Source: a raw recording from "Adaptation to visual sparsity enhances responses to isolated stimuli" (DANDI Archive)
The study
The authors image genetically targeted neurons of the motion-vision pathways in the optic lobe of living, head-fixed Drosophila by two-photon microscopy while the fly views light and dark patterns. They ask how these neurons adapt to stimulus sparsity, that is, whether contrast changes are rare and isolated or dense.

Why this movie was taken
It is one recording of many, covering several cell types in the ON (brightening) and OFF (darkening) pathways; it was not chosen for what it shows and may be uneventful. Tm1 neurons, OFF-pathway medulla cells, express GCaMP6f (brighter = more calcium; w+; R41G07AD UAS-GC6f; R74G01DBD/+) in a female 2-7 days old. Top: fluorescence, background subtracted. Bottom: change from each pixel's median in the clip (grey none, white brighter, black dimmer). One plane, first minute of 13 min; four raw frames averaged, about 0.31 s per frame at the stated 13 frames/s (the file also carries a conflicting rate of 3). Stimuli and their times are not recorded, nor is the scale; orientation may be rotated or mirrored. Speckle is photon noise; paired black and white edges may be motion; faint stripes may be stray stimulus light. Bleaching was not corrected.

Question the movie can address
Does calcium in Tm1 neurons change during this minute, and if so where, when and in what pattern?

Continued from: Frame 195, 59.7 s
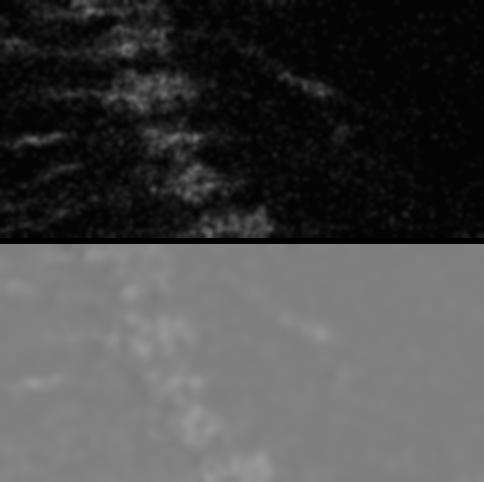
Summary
Tm1 neurons carry local darkening signals from medulla to lobula, one cell per visual column, and help drive T5. Depolarisation admits calcium, so GCaMP6f in this row of arbors gives a slow reading of each column's drive. Fine axons leave the arbors on the far side, so they are probably medulla arbors rather than lobula endings. From about 5 to 18.5 s the columns rose and fell in a 2 s rhythm, seven cycles, in step with stray stimulus light: the edge and far-end structures rose when it dimmed, the arbor next to the edge one about half a second earlier. One brief rise, mainly in that arbor, followed the return of light at 21.2 s. Under steady light the row then alternated between rest and ordered sweeps. Calcium passed from the edge end to the far end at about 27.1 to 28.0 s and 55.4 to 56.3 s, and the opposite way at 37.8 to 39.4 s and 45.8 to 47.1 s. Each crossing took about 0.8 to 1.2 s, and columns began falling within about 0.3 s of their peaks. Incoming axons broadly followed the same order. Clear rests fell at 23.1 to 26.5, 30.8 to 37.5, 42.2 to 45.2 and 52.3 to 54.5 s. Moving dark edges or bars probably caused the sweeps. The light dimmed again at 57.2 s, with a further rise at the far end, and by 59.7 s most columns were only slightly raised.

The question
Yes: calcium changes clearly, in the arbors and their axons, as brief responses lasting about a second. The where, when and pattern are answered clearly for the rhythm and for the four sweeps, because arbors stay in place while their ranking changes. At 27.7 s the middle columns lead; at 39.1 s the edge side leads while the others fade. A second fly's Tm1 recording shows the same flicker and four sweeps within about a second of the same times, with the same alternation of order along the row, so the pattern follows the stimulus, not chance or movement. Only the bright swelling at 7.4 to 8.3 s may be movement. The exact patterns shown remain a guess, since only stray light reports them, and the movie cannot show adaptation to sparsity.

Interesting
1. Sweeps in both directions take similar times. This could mean Tm1 passes on timing without direction preference along this axis. I am moderately sure of the similarity, given four sweeps and 0.3 s sampling. Faster imaging with edges of known speed and direction would test it.

2. The arbor next to the edge one rises during the bright phase of the flicker and after the light returns at 21.2 s, as if following brightening. In other work Tm1 terminals did not respond to bright bars [PMC8371135]. Surround drive or a different local pattern could explain it. I am fairly sure of the timing, unsure of the cause. Small bright and dark spots in its receptive field would test it.

3. Some columns rise again soon after a sweep (28.3, 39.7 to 40.0, 56.6 s) without a clear order along the row, and no such shared rise followed the one at 46 s. At 28.3 s only half of one arbor rises. A second dark feature, or rebound after inhibition, is possible. I am fairly sure the rises are real. Single isolated edges would separate the causes.

4. An oblique neurite beyond the row brightens with the edge end: late in sweeps ending there, early at 27.1 and 55.4 s. It runs beside other fine fibres leaving the arbors, so it is probably a Tm1 axon on its way to the lobula. I am fairly sure it is active, less sure which column it serves. Single-cell labelling and a z-stack could identify it.

